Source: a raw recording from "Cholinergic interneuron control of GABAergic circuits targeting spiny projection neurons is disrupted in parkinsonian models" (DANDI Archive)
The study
The authors compare healthy mice and Parkinson's disease models, asking how striatal cholinergic interneurons, which release acetylcholine, influence GABAergic circuits that target spiny projection neurons.

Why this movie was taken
It is one of many repeated trials made to measure acetylcholine signals around electrical stimulation in control and model mice; nobody chose it for what it shows. This is a control male C57BL/6 mouse (mouse 3, slice 2, field 3, trial 3), in a live 280 µm sagittal striatal slice. Two-photon imaging (920 nm) of GRAB-ACh3.0, a membrane sensor that brightens on binding extracellular acetylcholine. Left: fluorescence, fixed contrast. Right: dF/F against the 3 s before the pulse, black -20% to white +150%. The field is a disc 50 µm across; black corners and central dot are unscanned. Clip 0 to 8.888 s, 174 frames, about 51 ms apart; no printed clock. One electrical pulse is logged at 4.95 s, from a bipolar electrode outside the field. Frames are smoothed over three frames and in space (more strongly on the right), limiting fine timing and detail; fine flicker is photon noise. Motion and bleaching are uncorrected. Structures are unlabelled; the caption names no drug.

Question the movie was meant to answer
Does the sensor signal change around the pulse in this field and, if so, when, where and for how long?

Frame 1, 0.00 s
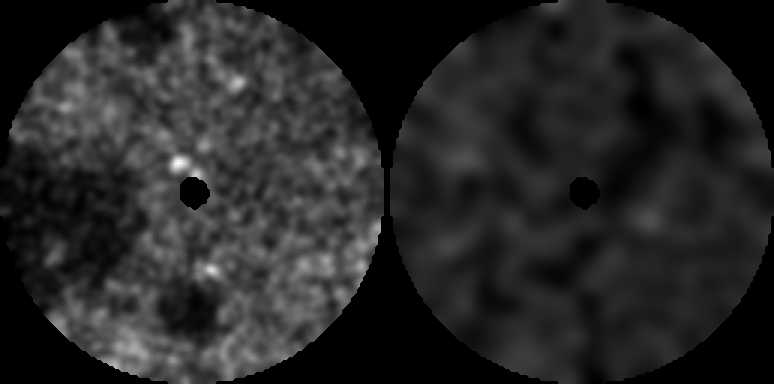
This patch of striatal neuropil is a dense weave of spiny projection neuron dendrites, glia and axons. Cholinergic interneurons make up only a percent or two of striatal neurons, but their highly branched axons supply most of the local acetylcholine. They typically fire on their own, even in slices, and acetylcholinesterase quickly breaks down what they release. Nicotinic receptors on GABAergic interneurons and dopamine axons, and muscarinic receptors on spiny neurons and on the cholinergic terminals themselves, read that signal. The pulse will test how much acetylcholine local axons release together, and how long it lasts before it is cleared. It may excite cholinergic axons directly or through other fibres.

Sensor-bearing membrane fills most of the field with fine, grainy fluorescence, as expected for thin processes too small to resolve. The large dark zone, roughly 15–20 µm across, and a smaller one of about 8 µm hold little sensor; they are probably cell bodies or a myelinated axon bundle. The few bright spots could be sensor clusters or autofluorescent granules.

The tissue is unstimulated, and dF/F lies near zero, with faint patches that photon noise could explain. Tonic acetylcholine may be present, but it would be part of the baseline, so a flat dF/F does not mean there is none.

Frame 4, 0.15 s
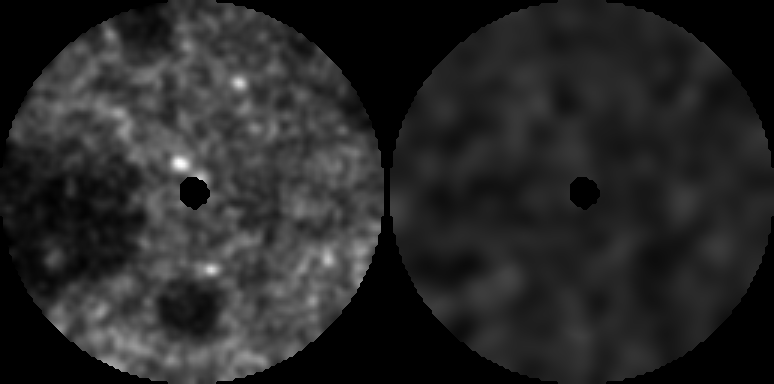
The neuropil stays at rest, with no acetylcholine release that the sensor can distinguish from noise. The faint dF/F patches of the first frame fade or rearrange within 50–150 ms, and they are as often dark as bright. In other control slices of this study, the sensor signal takes about 0.15–0.25 s to halve after an electrical pulse, so a real local release should usually outlast these patches; photon noise explains them better. Cholinergic interneurons typically fire only a few spikes per second and not in tight synchrony, so a window this short could contain few or no spikes from the axons here. Small or steady release could also go unseen.

The bright spots and sensor-poor zones hold their positions, which supports real, stable structures rather than noise. The spots do not stand out in dF/F, so their brightness does not mark acetylcholine being released there; sensor clusters or autofluorescent granules remain possible.

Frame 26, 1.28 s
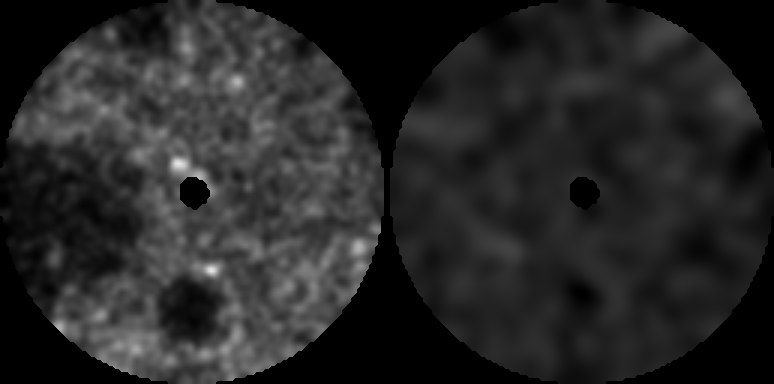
The neuropil remains at rest through another second, with no acetylcholine rise that stands out from photon noise. dF/F patches appear in different places from one sampled moment to the next, and none persists or spreads as a released pool of transmitter bound to sensor should.

The longer window makes a simple lack of spikes a less complete explanation. At typical slice firing rates, an active cholinergic interneuron would probably have fired at least once, and axons from several such cells usually overlap in a patch this size. Their spikes may be too unsynchronised, or release too sparse, to lift the signal above noise; the local cells could also be silent. The frames cannot separate these.

Averaged over the neuropil, the signal sits about 2–3% above the reference taken just before the pulse, so it is set to sag slightly by then. The same slow sag in other slices makes bleaching the likelier cause, although a small fall in acetylcholine tone would look alike.

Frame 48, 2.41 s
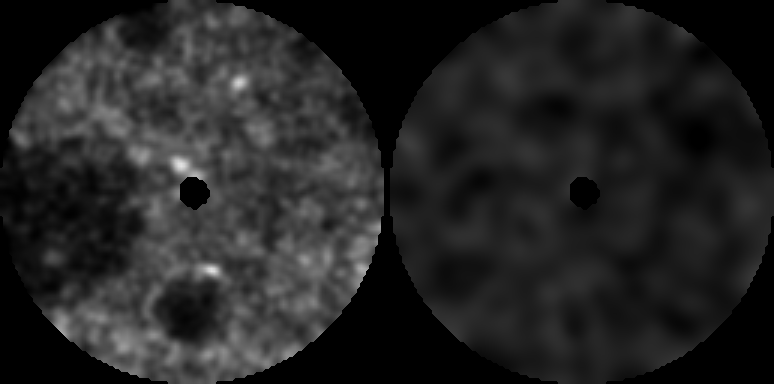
The neuropil stays at rest, with no acetylcholine transient that stands out from noise; more than two seconds have now passed without one. Weak dF/F patches still change place between sampled moments about 0.15–0.2 s apart, whereas a real release should fade in place over several frames. The flicker is no stronger over the large sensor-poor zone than over neuropil, so it follows no anatomy that would suggest release.

The longer quiet makes a large, synchronous spontaneous release from local cholinergic axons less likely in this stretch, though scattered single-spike release could still be hidden. From about 1.95 s the tissue is also supplying its own dF/F reference, so an average near zero is partly built in; only brief departures from it would be informative, and none is clear. The sensor-poor zones and bright spots hold their places, so the slice is stable enough for a before-and-after comparison.

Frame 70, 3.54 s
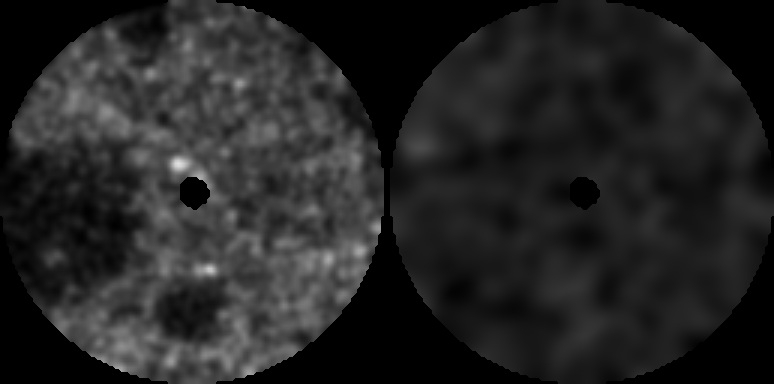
The neuropil is still at rest, with no acetylcholine release that stands out from noise and about 1.4 s left before the pulse. A faint dF/F patch at the edge of the large sensor-poor zone near 2.98 s rises to about 20% and is gone within 0.1 s, no longer than the three-frame smoothing would spread a single noisy frame. A similar patch on that zone's upper border has only just appeared at 3.54 s, so its persistence cannot yet be judged. Noise is the likelier source of both.

If local cholinergic axons are firing, they are probably doing so out of step, with acetylcholinesterase removing each small release before the releases add up. Without a large recent release, muscarinic autoreceptors on the terminals should carry little extra inhibition into the pulse, though tonic acetylcholine could still restrain them unseen.

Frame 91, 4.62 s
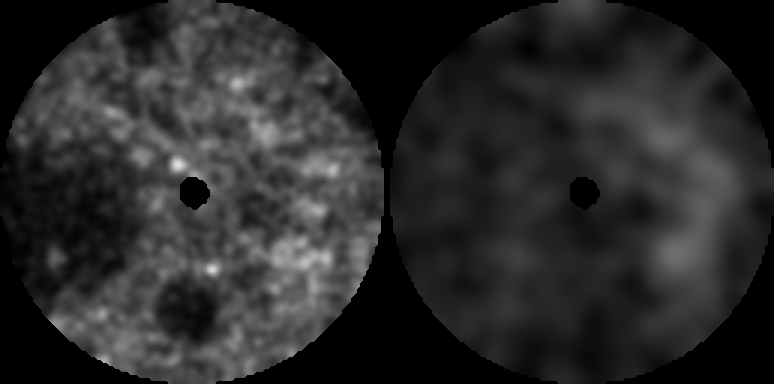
Cholinergic axons have just released acetylcholine on their own, about 0.3 s before the logged pulse. After a quiet stretch lasting to about 4.52 s, sensor brightens by roughly 25–45% at 4.62 s in an arc of neuropil opposite the large sensor-poor zone, covering about a fifth of the neuropil with two or three stronger spots. Raw fluorescence rises there equally, while neuropil on the other side of the field changes by only about 2% and structures hold their places, so movement, laser drift and photon noise cannot explain it. Averaged over areas this broad, earlier patches reached no more than about 15%.

The patchy, one-sided rise suits a spontaneous spike in one axon arbor, or near-synchronous spikes in a few, with acetylcholinesterase limiting spread between release sites. In modelling work, acetylcholine barely reaches micromolar levels 5 µm from a release site (PMC8878708), so an arc this long probably reflects many varicosities releasing together. Three-frame smoothing cannot carry the pulse response back this far, and the response to a pulse fills the neuropil in other slices. If release is this large, terminals may meet the pulse partly depressed by vesicle depletion or autoreceptors.

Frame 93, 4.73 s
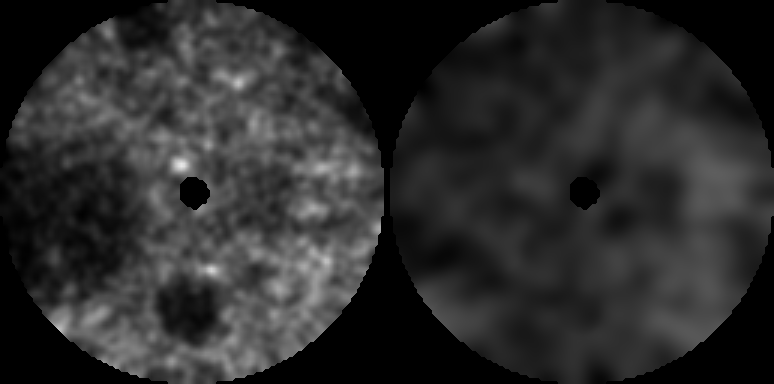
Acetylcholine released just before the pulse is now leaving the sensor. The arc of raised signal is strongest at about 4.67 s, when it is some 35–40 µm long, about 10 µm wide and averages roughly 34% dF/F with spots near 50%. By 4.73 s that average has fallen to about 25%, and raw fluorescence there dims too.

The signal rises quickly, stays in the same neuropil and fades together over several frames, as sensor loaded by one brief release should. The lower edge of the field brightens a frame or so after the middle of the arc. Rim and middle are read at different moments in each scan, which may explain much of that lag; short-range diffusion or slightly later release sites could add to it. Acetylcholinesterase probably confines the transmitter, since the opposite neuropil stays within a few percent of rest.

With no fresh peak, a brief discharge of one or a few cholinergic arbors is more likely than sustained firing. The logged pulse is still about 0.2 s away and may arrive on a locally raised baseline.

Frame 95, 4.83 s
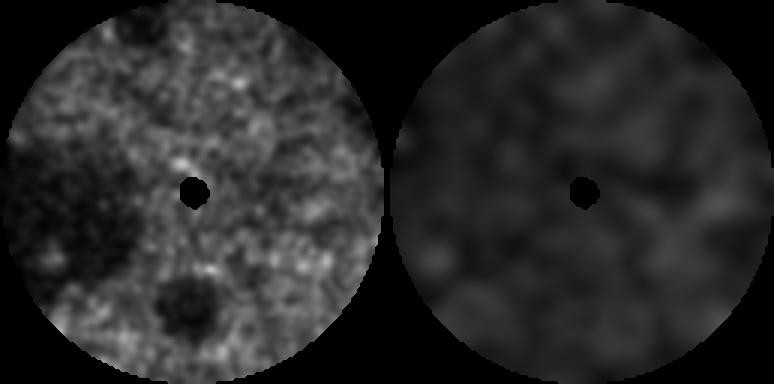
Acetylcholine released in the neuropil opposite the large sensor-poor zone has mostly left the sensor, about 0.12 s before the logged pulse. The arc loses its upper part first, softens at 4.78 s, and by 4.83 s averages only about 12% dF/F with patches to 25%; raw fluorescence there falls too.

The signal loses about a third with each frame and halves in roughly 0.1 s. That smooth fall supports a real, brief release cleared by acetylcholinesterase, rather than noise. In striatal slices, blocking acetylcholinesterase prolongs signals from this same sensor (PMC13449880), so the decay can follow transmitter clearance and not only the sensor's own unloading.

About 3% of extra signal remains in the opposite neuropil, so the release did not recruit the whole field. A small spot inside the sensor-poor zone has also brightened over a raw speck, but only to about twice the usual scatter there. The pulse should meet nearly unloaded sensor, though terminals in the arc may still be depressed by their recent release.

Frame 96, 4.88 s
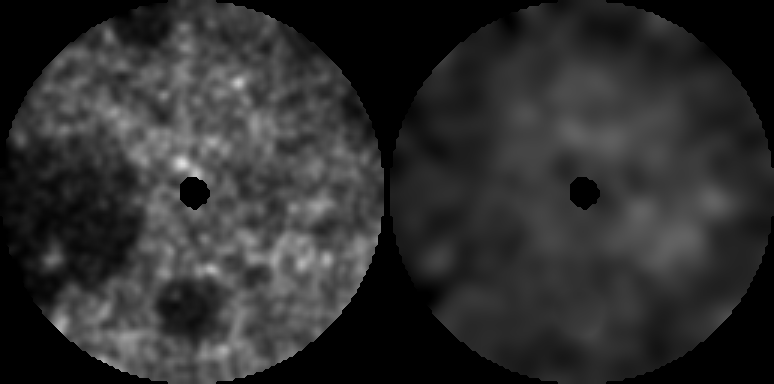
Acetylcholine signal is rising across the neuropil around the field's centre, and this is most likely the first trace of the evoked release. dF/F climbs there from about 5% to 24%, with patches near 40%, including neuropil beyond the earlier arc, while the rim stays near 4%. Raw fluorescence rises by the same proportion, and the change is many times the usual scatter of this area, so noise cannot explain it.

This label precedes the logged pulse by about 0.07 s, but three-frame smoothing brings in a quarter of the next frame, whose scan includes the pulse. The same faint centre-first trace appears at this moment in most other slices of the study, control and disease model, which a chance spontaneous release would not do. It therefore does not mean that release began before the pulse. A centre-only trace also fits a scan that reads the centre after the pulse and the rim before it. Cholinergic axons recruited together should brighten sensor broadly, and if so the signal should climb steeply over the next two frames.

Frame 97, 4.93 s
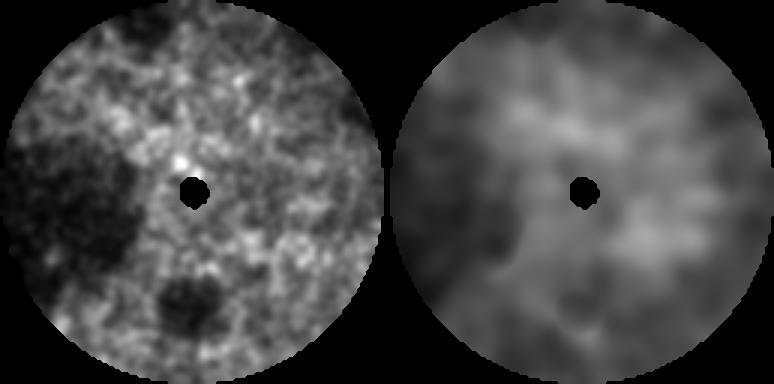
Cholinergic axons are now releasing acetylcholine together in response to the pulse. In one frame step, dF/F rises from about 24% to 63% in the inner neuropil, with patches near 80–90%, and from about 4% to 28% near the rim, well beyond the area of the 4.62 s event. Raw fluorescence climbs equally. This supports evoked release as the source of the 4.88 s trace; the label precedes the pulse by about 0.02 s, but this frame's scan runs past it.

The neuropil brightens on all sides of the centre, and the rim lags in every direction. Axonal spikes should cross 50 µm in well under a millisecond, so many release sites would appear to fire together at this frame rate. The same centre-before-rim order appears in other slices, so it probably reflects when each part was scanned, not acetylcholine spreading outward. The patches could reflect denser release sites or more responsive sensor.

The large sensor-poor zone stays near 10% dF/F, partly because dim areas are damped in that measure, and structures hold their places, which argues against movement or a stimulus flash. Nicotinic receptors on GABAergic interneurons are probably being activated now, though this sensor cannot show it.

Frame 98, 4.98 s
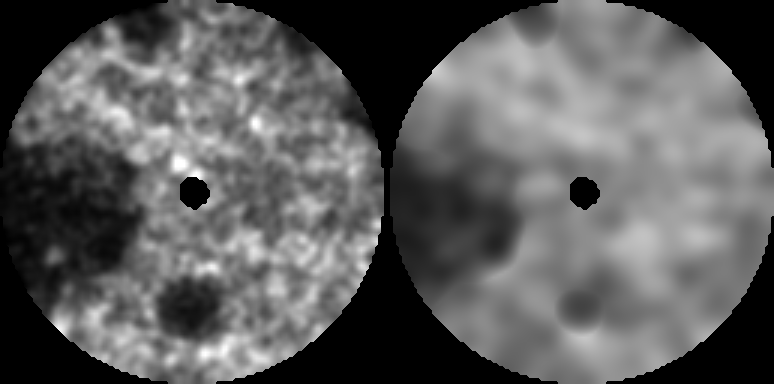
Acetylcholine released by the pulse now engages sensor throughout the neuropil, including the rim that lagged one frame earlier. The neuropil median climbs from about 43% to 74% dF/F, with patches just above 100%. The outer neuropil opposite the large sensor-poor zone gains most, from about 31% to 72%, while patches that were already strong gain less. Raw fluorescence rises there too.

This filling-in of the rim probably does not show transmitter spreading outward, since the rim and centre were read on opposite sides of the pulse. The more even signal now fits dense, overlapping cholinergic axons releasing together, helped by short-range diffusion.

Neuropil that released at 4.62 s responds as strongly as the rest: it gains nearly 70 percentage points above its level just before the pulse, as does neuropil outside the arc. No depression from vesicle depletion or autoreceptors is visible, although direct stimulation may recruit different axons there.

The large sensor-poor zone gains only about 13% in its core, and the smaller one about 35%; damping of dim areas exaggerates both contrasts, but raw fluorescence also rises less there. Continued rise may reflect sensor binding and frame averaging, without requiring further release.

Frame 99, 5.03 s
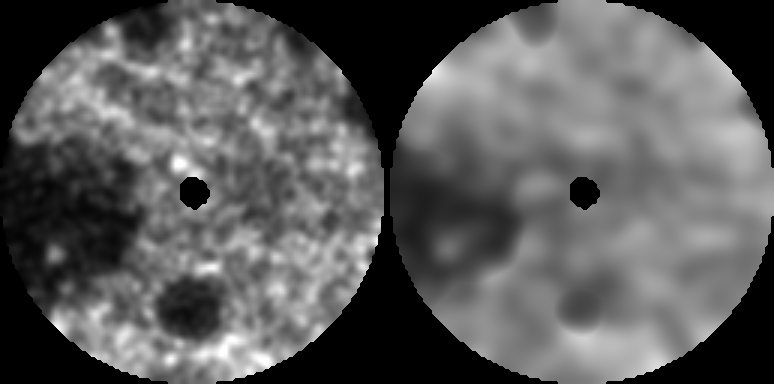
Acetylcholine release has probably passed its peak in the inner neuropil, while sensor nearer the rim stays strongly engaged. Around the field's centre, dF/F falls from about 77% to 61%, and raw fluorescence dims there too. The outer neuropil still rises, from about 70% to 78%, most along the lower edge. A single synchronous volley from cholinergic axons, followed by rapid breakdown by acetylcholinesterase, would explain why no fresh broad rise appears.

The centre leading both the rise and the first fall fits the scan-timing explanation better than release spreading outward, though local differences in clearance remain possible. The central drop is about 16 percentage points over an area whose usual scatter is under 2%, so it is a real loss of bound acetylcholine rather than the end of a noisy peak.

A spot inside the large sensor-poor zone reaches about 35% dF/F, with single points near 55%, over a raw speck nearly as bright as neuropil. The rise is about four times the usual scatter there, so a sensor-bearing process crossing the zone is likely.

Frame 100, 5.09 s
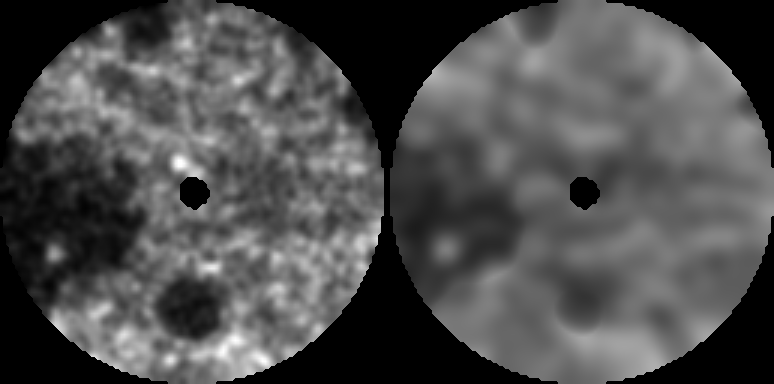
Acetylcholine is now leaving the sensor faster than any release can replace it throughout the neuropil. The outer neuropil, which was still gaining, drops from about 78% to 59% dF/F. Inner neuropil falls further, from about 61% to 45%, and raw fluorescence dims with it. The inner decline has therefore held, as expected if cholinergic axons fired one volley and acetylcholinesterase is removing what they released; a second synchronous volley is unlikely.

The neuropil as a whole loses about a quarter of its signal in one 51 ms step. In other slices of this study, the signal loses about a fifth to a quarter over the same step, so the quick fall is typical of this sensor in this tissue rather than a sign of noise at the peak.

The spot inside the large sensor-poor zone strengthens to about 40%, with single points near 60%, over its raw speck, which brightens too. Its time course now resembles that of outer neuropil at a similar distance from the centre. This favours a sensor-bearing process there.

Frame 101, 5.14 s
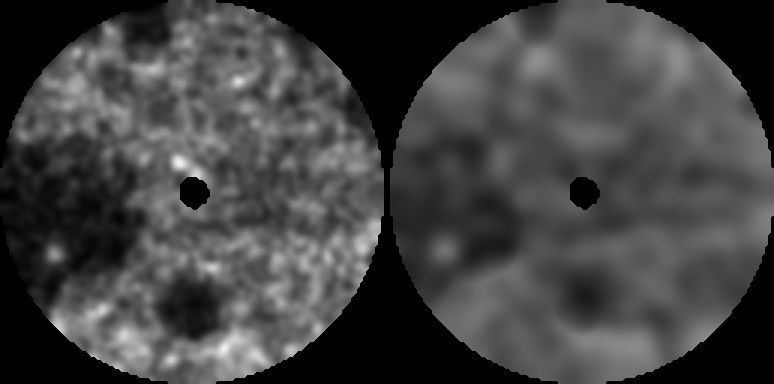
Acetylcholine bound to sensor keeps falling across the whole neuropil, about 0.2 s after the pulse, with no sign of renewed release. Opposite the large sensor-poor zone, dF/F drops from about 59% to 42%, with small patches near 25%, and the lower edge fades to about 49%. Raw fluorescence falls in proportion.

The signal has roughly halved from its peak within about 0.15 s. Acetylcholinesterase is the likely main cause: in striatal slices, an inhibitor of this enzyme left the single-pulse peak of this sensor unchanged but prolonged the signal (PMC13449880). The sensor therefore lets go fast enough to follow at least part of the clearance. Muscarinic autoreceptors or a pause in cholinergic interneuron firing could also limit further release, but neither is visible.

The curved strip in the outer neuropil dims in place rather than spreading, which fits local loss of binding. The spot in the large sensor-poor zone stays near 40% over its raw speck, in keeping with a sensor-bearing process.

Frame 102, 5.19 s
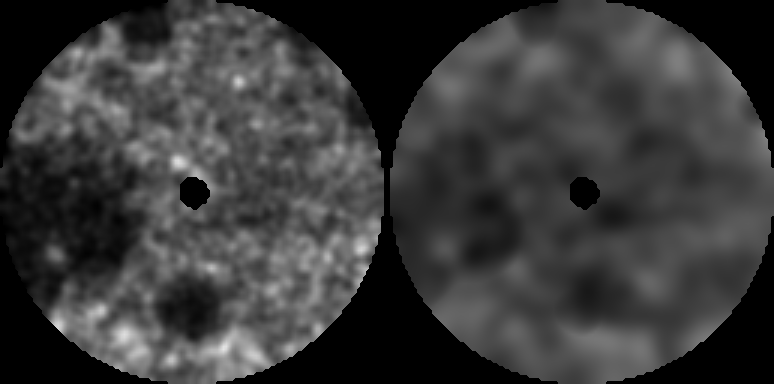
Acetylcholine keeps leaving the sensor about 0.25 s after the pulse, and the inner neuropil is nearing its resting level. There dF/F falls from about 30% to 19%, with small patches lower still. The outer neuropil fades too but holds near 34%, highest along the lower edge, while raw fluorescence dims in step. The rim's lag in scan timing explains part of this gap; the gap also widens in proportion, so sensor near the rim may be unloading a little more slowly. Because it does so in every direction around the scan centre, and not along any visible structure, a biological cause is doubtful.

Such a steady fall suits one cholinergic volley with acetylcholinesterase keeping free transmitter low; asynchronous release is not prominent. Free acetylcholine probably vanished sooner than this signal, so nicotinic receptors on GABAergic interneurons would get a brief drive, while muscarinic signalling in spiny neurons could outlast it unseen.

The spot in the large sensor-poor zone drops from about 40% to 25%, falling with the neuropil as a sensor-bearing process should.

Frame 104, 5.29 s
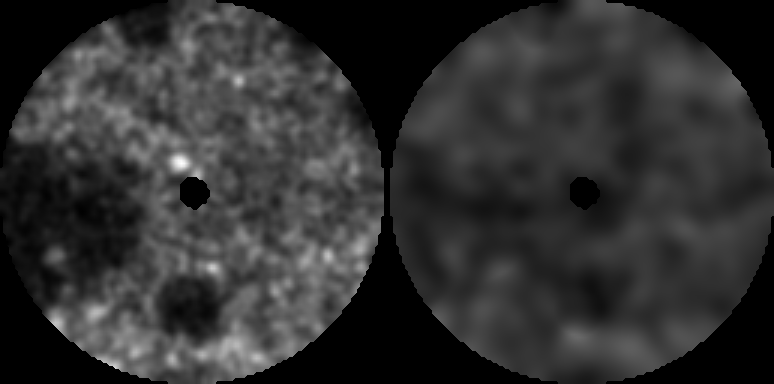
Acetylcholine has largely left the sensor about 0.35 s after the pulse, and the fall is slowing as the tissue nears rest. Averaged over the neuropil, dF/F drops from about 25% to 14% over 0.1 s, a smaller loss per frame than just after the peak, and patches near zero recur in the inner neuropil. Slowing as signal runs down is expected when bound sensor unloads without new release; a small asynchronous or spontaneous release could hide in this tail.

The absolute gap between inner and outer neuropil is shrinking, to about 10% against 20%, though the rim still holds twice the signal. Modestly slower loss near the rim, together with the scan lag, would give this. A patch along the lower edge still holds near 25–40%, fading in place through successive frames. Local release or clearance may differ there, but noise cannot be excluded.

The spot in the large sensor-poor zone no longer stands out in dF/F, though its raw speck remains. Its decline alongside the neuropil suits a sensor-bearing process.

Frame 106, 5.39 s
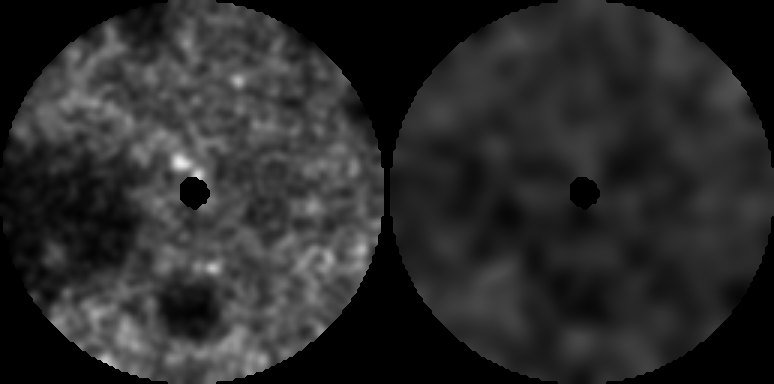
Acetylcholine signal is now close to its resting level across most of the neuropil, about 0.45 s after the pulse. From 5.29 to 5.39 s, average dF/F slips from about 14% to 7%, with raw fluorescence lower by a similar amount. The loss is small and leaves only scattered patches that are hard to separate from noise, so this looks like the last bound sensor unloading, with no sign of a second release.

The lower-edge patch fades in place to about 10%. Locally prolonged release therefore looks less likely than a modest lag or noise, and inner and outer neuropil now differ by only about 7 percentage points.

In other work, cholinergic interneurons often pause after a synchronous volley. If tonic acetylcholine contributed to the baseline here, a pause could pull the signal below it. No broad undershoot shows yet, but the remaining tail could mask one, or tone may be too low to detect.

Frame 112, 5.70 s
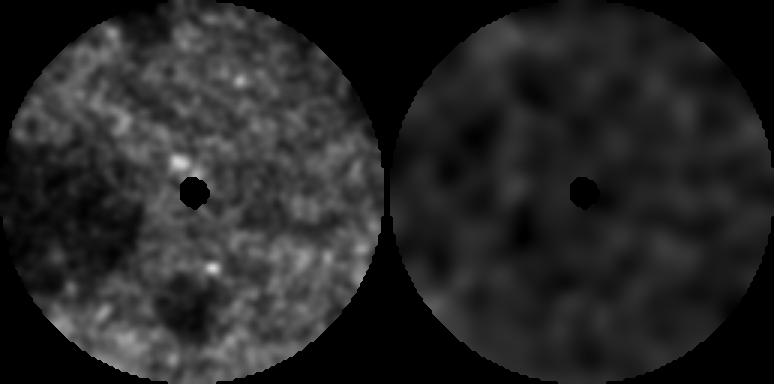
Acetylcholine signal has returned to about its resting level across the neuropil by roughly 0.75 s after the pulse, completing the evoked response within this field. Average dF/F settles from about 7% to 2%. The change is slow and small, so the last bound sensor has probably unloaded without renewed synchronous release; most of the visible response lasted about half a second, with a decay time constant near 0.17 s. A spot between the two sensor-poor zones reaches perhaps 25% near 5.50 s and fades within about 0.15 s, no more than noise can produce.

The inner–outer difference is no longer evident, so neither region shows lasting release or impaired clearance. Dark patches near the large sensor-poor zone shift from frame to frame and are poor evidence of acetylcholine falling below baseline. With little tail left to mask it, a large, broad undershoot is now less likely, but cholinergic interneurons could still be pausing if tonic acetylcholine contributes little to this sensor's baseline.

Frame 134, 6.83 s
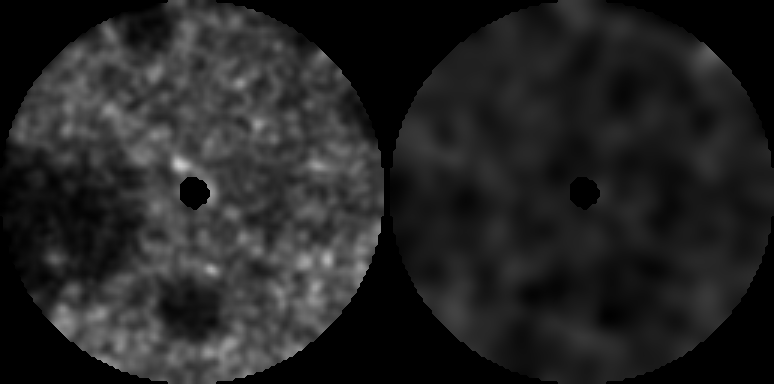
The neuropil stays at rest from about 0.75 to 1.9 s after the pulse, with no second acetylcholine release and no broad dip that stands out from noise. Averaged over the neuropil, dF/F settles near −1 to −2%, no lower than the slow decline already under way before the pulse predicts, and its light and dark patches change place between sampled moments. A patch at the rim opposite the large sensor-poor zone reaches perhaps 20–25% at 6.83 s, but it is small and has only just appeared, so noise is likely.

In other work, the pause in cholinergic interneurons is short and can be followed by rebound firing (PMC5993868). Neither shows here: any pause removes too little tonic acetylcholine to detect, and any rebound is too small or unsynchronised. The return to near the pre-pulse level also argues against lasting sensor loss or damage.

The raw speck in the large sensor-poor zone recurs without a matching dF/F rise, as a real structure should once acetylcholine has cleared.

